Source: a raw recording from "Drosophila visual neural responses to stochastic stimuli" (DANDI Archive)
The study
The authors changed ion channel expression in single cell types of the fly's motion-detection circuit and asked how the timing of the inputs to the direction-selective T4 and T5 cells relates to their speed tuning. Mi1 neurons are excitatory medulla inputs to T4, which responds to moving light edges.

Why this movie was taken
It is one of many recordings from control and manipulated flies, collected to measure the responses of individual cell types to visual stimuli. It was not chosen for what it shows and may be uneventful. This living female fly carries RNAi against the calcium channel cacophony in Mi1. Mi1 neurons in the optic lobe express GCaMP6f (brighter when calcium rises), imaged by two-photon at 930 nm. One greyscale fluorescence panel. The clip covers 0 to 59.69 s in 195 frames, each an average of 4 raw frames (about 0.31 s), so faster changes are blurred; times assume the stated 13 Hz, as the header's 3 Hz is taken to be an error. Contrast is fixed. The stored frames appear already motion-corrected; jumps and black margins can remain. Horizontal stripes or uniform flicker are probably stray stimulus light. The stimulus during this clip, the scale and the orientation are not recorded.

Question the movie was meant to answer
How does calcium in Mi1 neurons change over time during visual stimulation when cacophony is targeted by RNAi, and where in the field?

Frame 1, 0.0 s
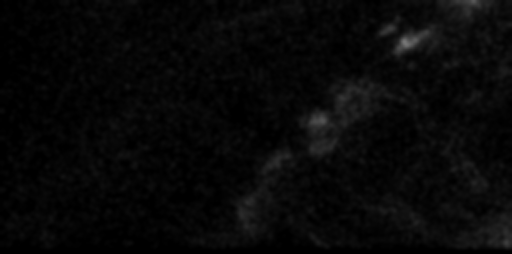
Mi1 neurons are columnar cells of the fly's medulla, about one for each point in visual space. Each sends a process from a cell body at the medulla's outer edge through the layers, with arbors mainly in M1, M5 and M9-M10. In other work, light lowers the glutamate that L1 releases onto Mi1, and inhibition through GluClα together with GABA receptors turns this into an ON response [PMC6845231], so Mi1 depolarizes to brightening and releases acetylcholine onto T4 dendrites in M10. Cacophony is the pore-forming subunit of the voltage-gated calcium channel that drives presynaptic release. Its RNAi should shrink or reshape calcium entry in Mi1 and so alter the timing of what T4 receives, though how much channel remains here is unknown.

GCaMP6f is dim in most labelled Mi1 processes at the start, consistent with low calcium. A broken, curved band of faint neuropil patches probably cuts through one arbor layer, with one brighter spot along it. A fainter arc may be another layer or a tract. The brightest structures, short and elongated beyond the band's end, could be active terminals, but also somata or neurites with more indicator. A single frame cannot separate calcium from expression or focal depth, so neither a visual response nor a knockdown effect can be judged yet.

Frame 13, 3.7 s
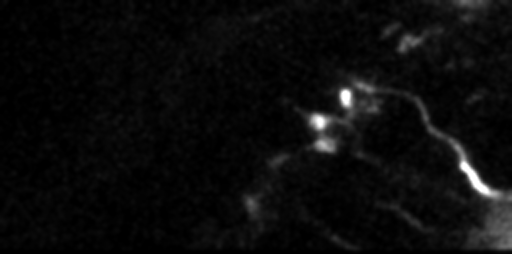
Calcium rises in individual Mi1 columns one after another. By 1.8 s a process is brightening along its length, and by 2.2 s a compact swelling at its end, probably an M9-M10 terminal, is strongly lit, as is a thicker stretch further along, perhaps an M5 arbor. Between 3.4 and 3.7 s two neighbouring terminals in the band brighten threefold in a single step while the first stays high. Each Mi1 samples about one point in space, so staggering could reflect light reaching adjacent points at different times. However, the background shows no stripes or flicker that would mark a changing display, so spontaneous activity is at least as likely.

The tissue shifts during the first second or so, and its settling into focus probably explains some early brightening. The later rise in terminals that hold position, beside clusters beyond the band that stay steady here, argues for calcium. These cells evidently still raise calcium despite cacophony RNAi, through remaining channel or other routes; without a control, its effect on size or timing is unknown.

The arc I called a layer or tract is mainly this single neurite.

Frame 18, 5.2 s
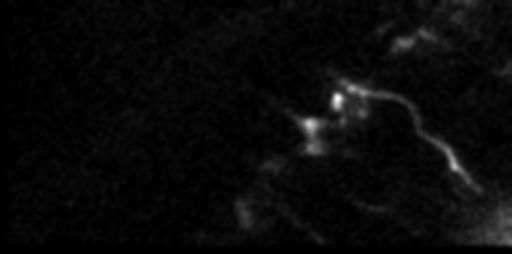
Calcium stays high in the lit Mi1 terminals, with small, unsynchronised changes rather than a clean decline. The uppermost terminal dims to little more than half by 4.6 s, then is bright again at 4.9 s although smearing should spread its light, so calcium entry probably continues there. The two neighbours soften, regain their peak at 4.3 s and then ease. Slow clearance of calcium by pumps and exchangers, plus GCaMP6f's own decay, would fit the easing, but the thick stretch of the long neurite dims, recovers and dims again along with the terminal, so small focus changes could contribute.

The larger change is the brain moving. The processes smear at 4.9 s, and by 5.2 s the tissue has shifted sideways and the thick stretch is largely lost, while the neurite nearer the terminals looks brighter and nearby thin neurites fade or change course. Such opposite changes along one process suggest a new optical section, not calcium spreading along it.

My reading of that stretch as an active M5 arbor now looks weak: it is smooth, unbranched and focus-dependent. No stimulus-locked response or cacophony effect can be inferred.

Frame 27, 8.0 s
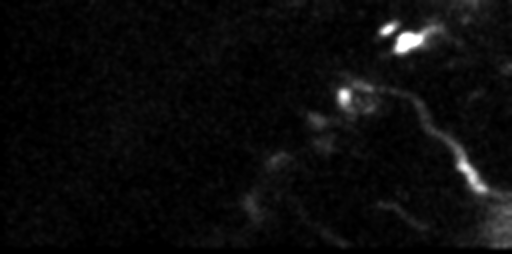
Calcium surges in a different set of Mi1 processes while two earlier active columns return toward baseline. The paired swellings beyond the band's end stay modest through 7.4 s, then brighten severalfold by 8.0 s while holding their place and shape. That favours rapid calcium entry over refocusing, so these clusters are active arbors that were merely quiet before. Their joint rise could mean two arbors of one cell or neighbouring columns driven together, by light in their part of visual space or spontaneously; the background shows no sudden change that would mark a stimulus.

The two adjacent terminals in the band fade, mostly after 6.2 s, as expected when calcium is cleared and GCaMP6f releases it. The uppermost terminal dips by 6.5 s and recovers along with its neurite by 7.7 s, just before the swellings surge, so columns do not change in unison. The neurite's thick stretch returns by 5.5 s as the tissue shifts back, supporting a focal cause for its loss.

Cacophony RNAi has not abolished large calcium signals, but without stimulus timing or a control, its effect remains unmeasured.

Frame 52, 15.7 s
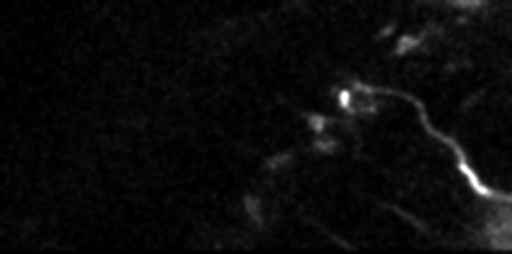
Calcium falls in the paired swellings beyond the band's end after their surge. They hold near their peak until about 8.9 s, fade stepwise to 11.7 s without moving, then stay low. GCaMP6f in other neurons decays in well under a second, so this multi-second fall probably reflects dwindling calcium entry or slow clearance, not just the indicator.

Columns stay out of step. The two adjacent band terminals brighten modestly by 10.5 s, just as the uppermost terminal and its long neurite dim. That cell is lowest at 11.4 to 12.0 s, more than doubles by 12.3 to 12.6 s, sinks again and then jumps at 15.4 s, while the band's lower patches barely change. Terminal, thin neurite and thick stretch fall and rise together, as expected if calcium changes throughout one Mi1 cell. The dip between the two rises is less certain, because the tissue shifts and blurs around 12.9 to 13.5 s, but the 15.4 s jump comes in steady tissue. My purely focal reading of the thick stretch was therefore probably too strict.

Alternating columns would suit local light changes or spontaneous activity. Despite cacophony RNAi, signals rise repeatedly; any slowing cannot be judged without a control.

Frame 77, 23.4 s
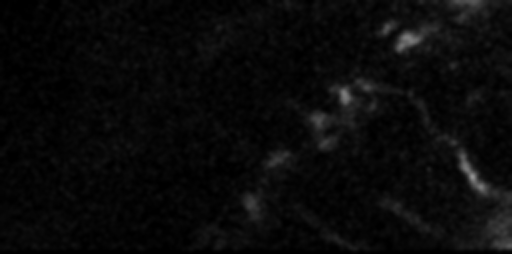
Calcium peaks together in Mi1 processes that had been out of step, then drops in all of them. Between 16.0 and 16.6 s the two adjacent terminals and the paired swellings beyond the band more than double together, one terminal with a thin neurite now visible, while the uppermost terminal and its long neurite are still high. By 18.2 s all have fallen steeply. The cell with the long neurite falls first: it has lost about half its signal by 17.2 s, when its neighbours have lost only about a quarter. The lower band patches and other thin neurites barely change, so a general loss of focus is unlikely. A shared drive that ends could withdraw excitation from several columns; no abrupt change in stray light accompanies the rise or the fall, so a spontaneous event is possible.

The paired swellings lose most of their signal within 1.3 s, so their earlier multi-second fall probably reflected lingering calcium entry, rather than inherently slow clearance as I had allowed.

Activity then stays low; the extra dimming at 20.9 s accompanies tissue movement and blur. By 23.1 s the uppermost terminal and the thick stretch partly recover together, consistent with renewed calcium entry in one cell. The cacophony effect remains unmeasured.

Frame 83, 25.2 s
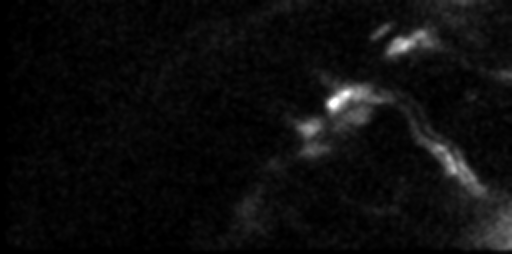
Calcium surges through what is probably one Mi1 cell, with its neighbours changing less and at other times. Between 24.0 and 24.6 s the uppermost terminal, its long neurite and the thick stretch brighten about threefold together, holding their place. The paired swellings had already doubled by 23.7 s and hold level during the surge; the two adjacent terminals creep up and rise more clearly only by 24.9 s, and the lower band patches change little. That strengthens the whole-cell reading over focal drift, though the smaller flicker of the neurite at 23.7 to 24.0 s may be focal. Mi1 is known to signal with graded potentials, so depolarization probably spreads along the cell and opens calcium channels throughout; no direction of spread is resolved here.

The brain then moves. By 25.2 s the neurite appears doubled, probably because averaging merged two positions rather than because a second neurite became active, so the terminal's stretched shape and the neurite's dimming cannot be read as calcium changes.

A rise within about 0.6 s shows that fast calcium entry persists despite cacophony RNAi, through residual or other channels. Its trigger is unknown.

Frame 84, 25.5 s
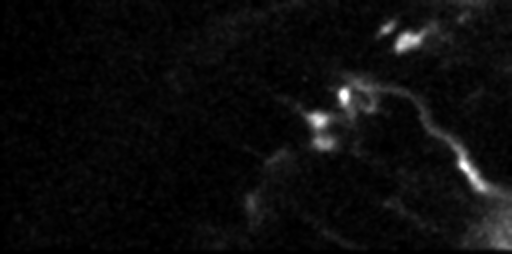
Calcium has now risen in the two adjacent terminals as well, while the Mi1 cell that surged at 24.6 s still holds high calcium. Compared with the sharp view of the same optical section at 24.6 s, both adjacent terminals are about twice as bright and the paired swellings beyond the band are brighter too. Refocusing cannot account for a rise between two equally sharp views, so calcium entry is the likelier cause. The neighbours thus follow the first cell by less than a second, as a shared drive with different latencies or separate spontaneous events could produce.

The long neurite is a single process again, which supports the earlier view that its doubling came from averaging two brain positions, not from a second active cell. The terminal's stretched shape has likewise collapsed into a compact spot.

The diffuse patch beside the terminal resolves again into a fine, hooked process near the end of the neurite. It may be a side branch of the same cell's arbor, but it could belong to a neighbour crossing in this plane. This step adds nothing about the effect of cacophony RNAi.

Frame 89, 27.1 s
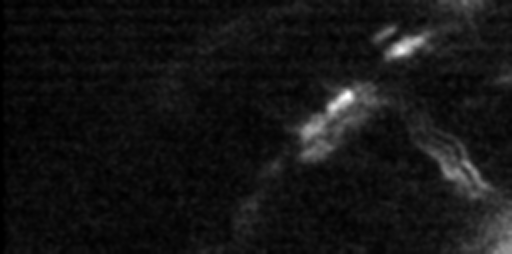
Light from the visual display probably switches on at about 26.8 s. The background, free of stripes until now, roughly doubles within that averaged frame and is about three times as high by 27.1 s, with clear stripes. The earlier surges therefore ran without detectable display light, which makes spontaneous activity their likeliest source. The brain lurches just after the light appears, perhaps because the fly reacts to it.

Beforehand, calcium falls in the paired swellings beyond the band while the neighbouring Mi1 cell stays active. The swellings hold their place but lose about two-thirds of their signal between 25.8 and 26.5 s, whereas the uppermost terminal and thick stretch remain bright, so a general loss of focus is unlikely. Calcium entry probably ends there first, leaving clearance to dominate.

The hooked process now nearly closes a loop between the long neurite and the terminal, strengthening the idea that it is one cell's branching arbor.

At 27.1 s motion stretches the terminals and splits the neurite into parallel copies. The swellings nevertheless brighten from 26.8 s, although smearing should spread their light. That would suit an ON response to the display, but one blurred frame in a moving plane cannot establish it, nor a cacophony effect.

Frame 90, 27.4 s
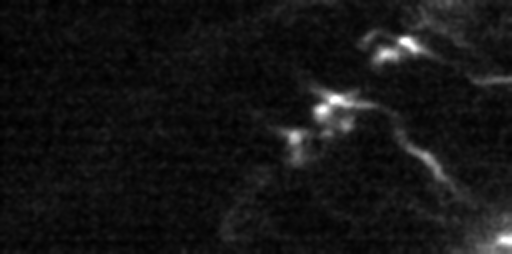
The Mi1 cells probably still hold high calcium as the brain steadies under the newly lit display, and their arbors can be read again. The long neurite is one process once more, so its parallel copies at 27.1 s were most likely the same neurite averaged over several brain positions. In this plane it runs without an obvious break into a bright swelling with fine spurs. The upper terminal is probably the compact swelling beside it, and smaller swellings cluster nearby. That suits a branching Mi1 arbor with several varicosities, although neighbouring cells may contribute.

The swellings beyond the band stay bright now that the smearing has gone, so their brightening at 27.1 s was probably not just blur. A shift in focal plane remains possible, because the tissue has also moved sideways and a neurite segment beyond these swellings comes into view. A compact spot sharpens from diffuse glow beyond the neurite's far end, which fits refocusing better than new calcium entry. The cacophony effect remains unmeasured.

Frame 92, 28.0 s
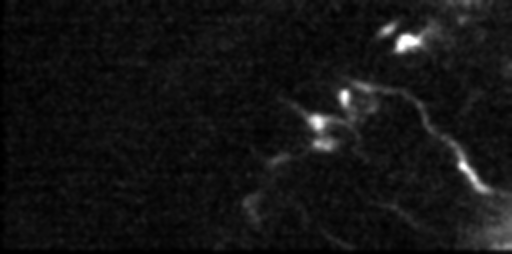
Calcium has probably risen in several Mi1 columns since the display light came on. The arbors smear and the long neurite splits into faint copies at 27.7 s, then the brain returns by 28.0 s to the section seen at 26.8 s. Set against that view, both paired swellings beyond the band are about three times as bright and the two adjacent terminals more than half as bright again, while the uppermost terminal hardly changes. A rise between matched, sharp views is unlikely to be refocusing. It would suit an ON response to the new light, delivered most strongly to some columns, but these swellings also surged before any display light was visible, so one occurrence is not proof.

Changes against the displaced frames at 27.1 to 27.7 s are less informative. The spurred swelling at the end of the long neurite, the extra bright swelling beyond the band and the neurite segment near it belonged to that other plane and vanish with it, while thin neurites around the adjacent terminals reappear. The cacophony effect remains unmeasured.

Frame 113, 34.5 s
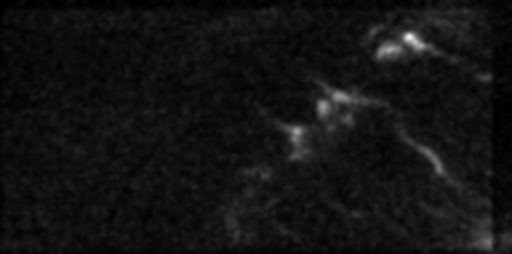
Calcium in one Mi1 cell flickers, peaks with its neighbours and then falls quickly, while the neighbours fall later. The uppermost terminal, long neurite and thick stretch stay bright until about 30.2 s and halve by 31.1 s. They are bright again at 32.0 and 32.6 to 32.9 s, before losing most of their signal by 33.5 s. These parts change together even though the terminal looks detached in this plane, supporting one cell. Small movements near 30.8 and 31.7 s exaggerate some dips, but the last fall, within about 0.6 s, is fast.

The two adjacent terminals fade by 30.8 s. They and the paired swellings beyond the band brighten sharply at 32.6 to 32.9 s, joining the first cell's peak. The swellings are still bright at 33.8 s, after the first cell has gone dim, so the columns diverge on the way down.

The stray light also changes. Steady stripes give way at about 32.0 s to a diffuse glow that varies from frame to frame: it dips, then brightens by 32.6 s, just before the joint peak. That would fit an ON response in several columns.

By 34.5 s the brain has shifted and a different section is in view, with a swelling back at the neurite's end, so brightness there cannot be compared. Any effect of cacophony RNAi on size or decay needs a control.

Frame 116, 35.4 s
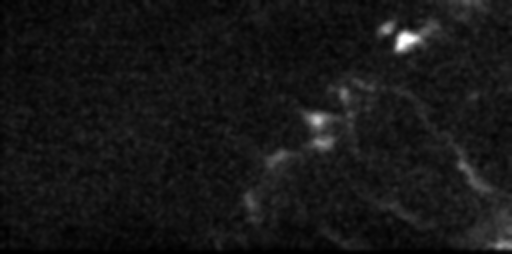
Calcium probably rises again in the brighter swelling beyond the band and in the two adjacent Mi1 terminals, while the cell with the long neurite stays low. Between 35.1 and 35.4 s, once the brain has mostly steadied, that swelling brightens sharply with little change of place or outline, and both adjacent terminals brighten more modestly. The uppermost terminal stays dim and its long neurite fades slightly, so the columns still do not act as one. The diffuse stray light, still varying, reaches its highest level so far in the same frame, so a local ON response is plausible. Spontaneous depolarization remains possible, and a beaded process appears below the uppermost terminal in the same step, so focus is still changing and may contribute.

Comparisons across the 34.8 s smear are unsafe, because the brain has moved into another section. The swelling at the neurite's end disappears again, as at 28.0 s, which supports its visibility depending on plane, not calcium alone. Rapid rises persist despite cacophony RNAi, though its effect on them remains unmeasured.

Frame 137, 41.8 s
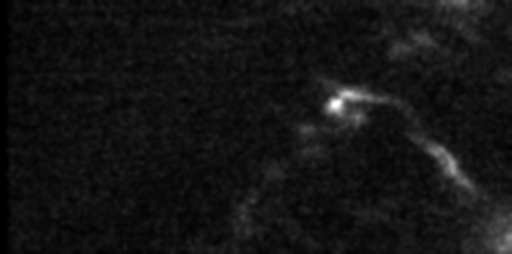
Calcium drains from the active Mi1 columns, stays low for several seconds, then surges in the cell with the long neurite alone. The two adjacent terminals peak at 35.7 s and lose most of their signal by 36.3 to 36.9 s, and the brighter swelling beyond the band by about 37.2 s, while the lower band patches change much less. The flickering stray light gives way to steady stripes at about 36.9 s, so these columns go quiet as light fluctuations end. That would suit loss of a brightening drive, with clearance taking over.

Between 40.6 and 41.2 s the uppermost terminal, long neurite and thick stretch brighten about fourfold together, in steady tissue, while the neighbours remain dim. The hooked side process reappears by 41.8 s as the brain shifts, and motion probably doubles the thick stretch. Because the rise precedes the shift, calcium entry through the cell is much more likely than focus.

This surge begins with the stray light still steady, as far as the background shows. A change in overall brightness is therefore probably not needed; a local pattern or spontaneous depolarization could drive this cell. Large signals persist despite cacophony RNAi, but its effect remains unmeasured.

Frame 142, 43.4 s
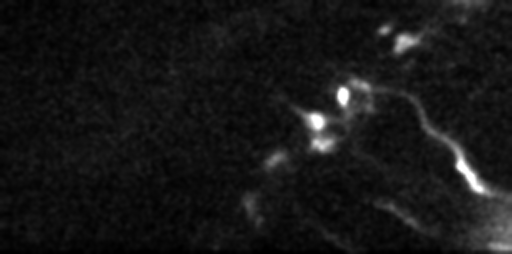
Calcium rises through the cell with the long neurite, then within about one averaged frame (0.3 s) in its neighbours too. With the tissue steady from 42.8 s, the uppermost terminal and thick stretch about double by 43.1 s and rise further. Only at 43.4 s do the two adjacent terminals jump threefold and the paired swellings double, all holding their place. The nearest lower band patch doubles as well, so it is probably an active arbor, not the steady reference I had used. One thin neurite also brightens, but others barely change, so refocusing cannot explain the jump.

The stray light has changed again. Stripes disappear at about 42.2 s, the glow falls to its lowest level since the display lit at 42.5 s, and it steps up at 43.4 s as the neighbours jump. An ON response across several columns fits this well. The first cell starts before that step, so it may sample a different point in the display or have its own drive.

The first cell probably dipped before this rise, because it was dimmer once the brain steadied at 42.8 s, but the smear at 42.5 s and a change of section hide how far or fast. The spurred swelling seen at 42.2 s belonged to that other section. Fast calcium entry across several columns persists despite cacophony RNAi; its effect remains unmeasured.

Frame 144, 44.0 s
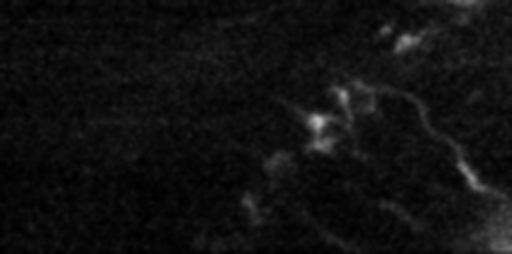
Calcium falls quickly in the Mi1 cell with the long neurite, and its neighbours follow about one averaged frame later. By 43.7 s the uppermost terminal, neurite and thick stretch have already dimmed, while the two adjacent terminals and the paired swellings beyond the band remain nearly as bright; by 44.0 s those have dropped too. The first cell thus both rose and fell first, as expected if one brief drive reached the columns in sequence. The stray light drops back at 43.7 s, so removal of a brief brightening could end the drive.

Most of the first cell's signal goes within about 0.6 s, as it did after 32.9 s and close to GCaMP6f's own decay elsewhere. When calcium entry stops, clearance is therefore fast in this cell.

Focus contributes by 44.0 s: the compact terminal gives way to a spot trailing a thin process, and nearby neurites also dim, so the last step overstates the calcium loss. A cacophony effect on decay still needs a control.

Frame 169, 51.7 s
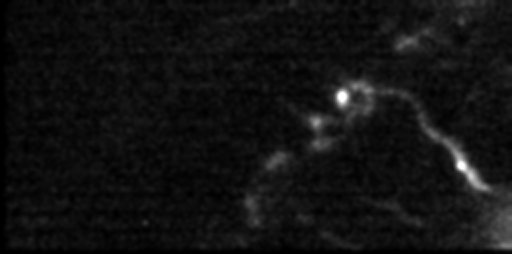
Calcium rebounds once in the cell with the long neurite, falls to a low in all the recorded Mi1 columns, then surges in that cell almost alone. Its terminal and thick stretch are bright again at 44.3 to 44.6 s, just after the flickering stray light steps up, while the adjacent terminals keep fading and have lost most of their signal by 45.2 s. The brain then swings into another section at 46.5 s. When it returns at 47.1 to 48.0 s, the long neurite and its terminal are very faint, although nearby thin neurites remain visible, so low calcium probably contributes along with any residual focus error.

At 48.3 s the terminal, neurite and thick stretch jump about fourfold together, and by 49.2 s they are brighter still, with the hooked side process visible. The adjacent terminals rise only modestly and the paired swellings stay low. The signal is still high at 51.7 s. The dip at 50.8 to 51.1 s coincides with tissue movement, so calcium entry probably continues for most of three seconds, as sustained depolarization would produce. The final bead may reflect a slight plane change.

Flicker had given way to steady stripes by 47 s, and they persist through the surge. As at 41.2 s, this cell fires without a change in overall stray light, so a local pattern or spontaneous depolarization is likely. The cacophony effect remains unmeasured.

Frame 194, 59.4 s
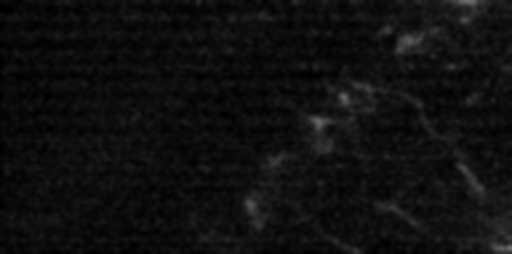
Calcium peaks across several Mi1 columns, falls, rises again in only some of them, then settles low. At 52.9 s the paired swellings beyond the band jump about fourfold in place, while the cell with the long neurite and the two adjacent terminals more than double. A smaller second peak follows at 53.5 s in that cell and the adjacent terminals, and all have dropped by 54.2 s with the neurite still well defined, so calcium entry probably ended and clearance took over. The low at 55.4 s is less certain, because the tissue blurs.

At 55.7 s the two adjacent terminals surge and stay high to 56.6 s. The upper terminal, neurite and thick stretch rise at 55.7 s, dip, and rise again at 56.6 to 56.9 s, while the paired swellings stay low. Signals are low by 57.5 s and remain so at 59.4 s.

Stray light is linked to this pattern. Stripes give way to varying diffuse glow at about 52.0 s, which dips at 52.3 s and steps up just before the joint peak; it dips again at 54.8 s and brightens as the adjacent terminals surge. Steady stripes return at 56.9 s and the columns go quiet. Joint rises at 32.9 and 43.4 s also followed a dip and brightening soon after flicker began, so ON responses probably contribute, though columns differ in which steps they follow. Repeated calcium entry persists despite cacophony RNAi; any change in size or timing needs controls.

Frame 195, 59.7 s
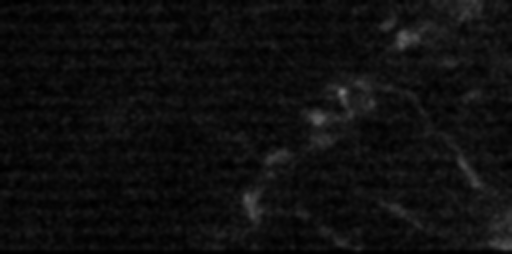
Calcium probably stays low across the Mi1 columns as the clip ends, with no new surge in any of them. The brain shifts slightly and another optical section comes into view. The long neurite fades near its terminal end, while the upper terminal becomes a spot trailing a thin process and faint branches appear beside it. The neighbouring terminal becomes more compact without clearly brightening. Such mixed changes fit refocusing better than calcium entry or clearance.

The trailing process resembles the one at 44.0 s, when calcium was also falling, so it probably belongs to this arbor's fine structure and shows only in certain planes. Its faintness fits a resting cell, but one moved frame cannot establish a true baseline. The step adds nothing about the trigger of the earlier surges or the effect of cacophony RNAi.

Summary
Mi1 neurons are columnar medulla cells that depolarize to brightening and excite T4; GCaMP6f reports the calcium that accompanies this. Here a few Mi1 columns repeatedly loaded and cleared calcium, often out of step. Until 26.8 s no display light was detectable, yet terminals lit one after another by 3.7 s, the paired swellings beyond the band surged at 8.0 s, several columns peaked together at 16.6 s and fell by 18.2 s, and what is probably one cell (upper terminal, long neurite and thick stretch) surged by 24.6 s, ahead of the adjacent terminals. These events were probably spontaneous. At 26.8 s stray light switched on. It then alternated about every 5 s between steady stripes and a varying glow (flicker at about 32 to 36.7, 42 to 46.8 and 52 to 56.6 s). Joint rises came at 32.6 to 32.9, 43.4 and 52.9 s, each soon after flicker began, and the adjacent terminals surged again at 55.7 s. The long-neurite cell also surged during steady light (41.2 and 48.3 to 51.7 s). Activity settled low by 57.5 s. Brain movement repeatedly brought other sections into view (27.1 to 27.7, 34.5, 42.2 and 46.5 s), so only matched sections should be compared.

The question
Partly. Calcium rises and falls in the upper terminal and its neurite, the two adjacent terminals and the paired swellings, with smaller changes in the lower band patches. The stimulus file is missing, but stray light gives rough timing: in all three flicker periods the adjacent terminals and paired swellings jump together within about 1.5 s of its start, after a dip and brightening, and go quiet once flicker ends. That supports ON responses in cells targeted by cacophony RNAi. The link is imperfect: frame-by-frame correlation with stray light is only borderline, similar surges occur without display light, and the long-neurite cell follows no simple rule. In two control recordings from the same dataset, calcium was higher during flicker than during steady light by about one standard deviation at most active sites; in this fly and two other cacophony-RNAi flies the difference was about 0.1 to 0.4. Fields, expression and stimuli may differ, so this suggests rather than shows weaker stimulus locking.

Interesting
1. Large, fast calcium surges occur before any display light is visible, and are as big as those during stimulation. Mi1 may be spontaneously active, whether or not because of the knockdown. I am fairly confident of the timing, less of the cause. Record control and RNAi flies in verified darkness.

2. Calcium rises together in the terminal, neurite and thick stretch of what is probably one cell (24.6, 41.2, 43.1 and 48.3 s). Depolarization may open channels throughout the cell, not only at release sites. Fairly confident of the shared rise; test with volumetric imaging of single cells, voltage imaging and knockdown of other calcium channels.

3. The paired swellings take nearly 3 s to fall after 8.9 s but mostly empty within 1.3 s after 16.9 s. Duration of calcium entry may set decay more than clearance does. Moderate confidence; test with light steps of different lengths in control and RNAi flies.

4. The long-neurite cell leads its neighbours by about 0.3 s at 43 s, both rising and falling, and falls first at 17.2 and 33.2 s. Sequential local input or cell differences could explain it. Low confidence in the cause; map receptive fields at full frame rate.

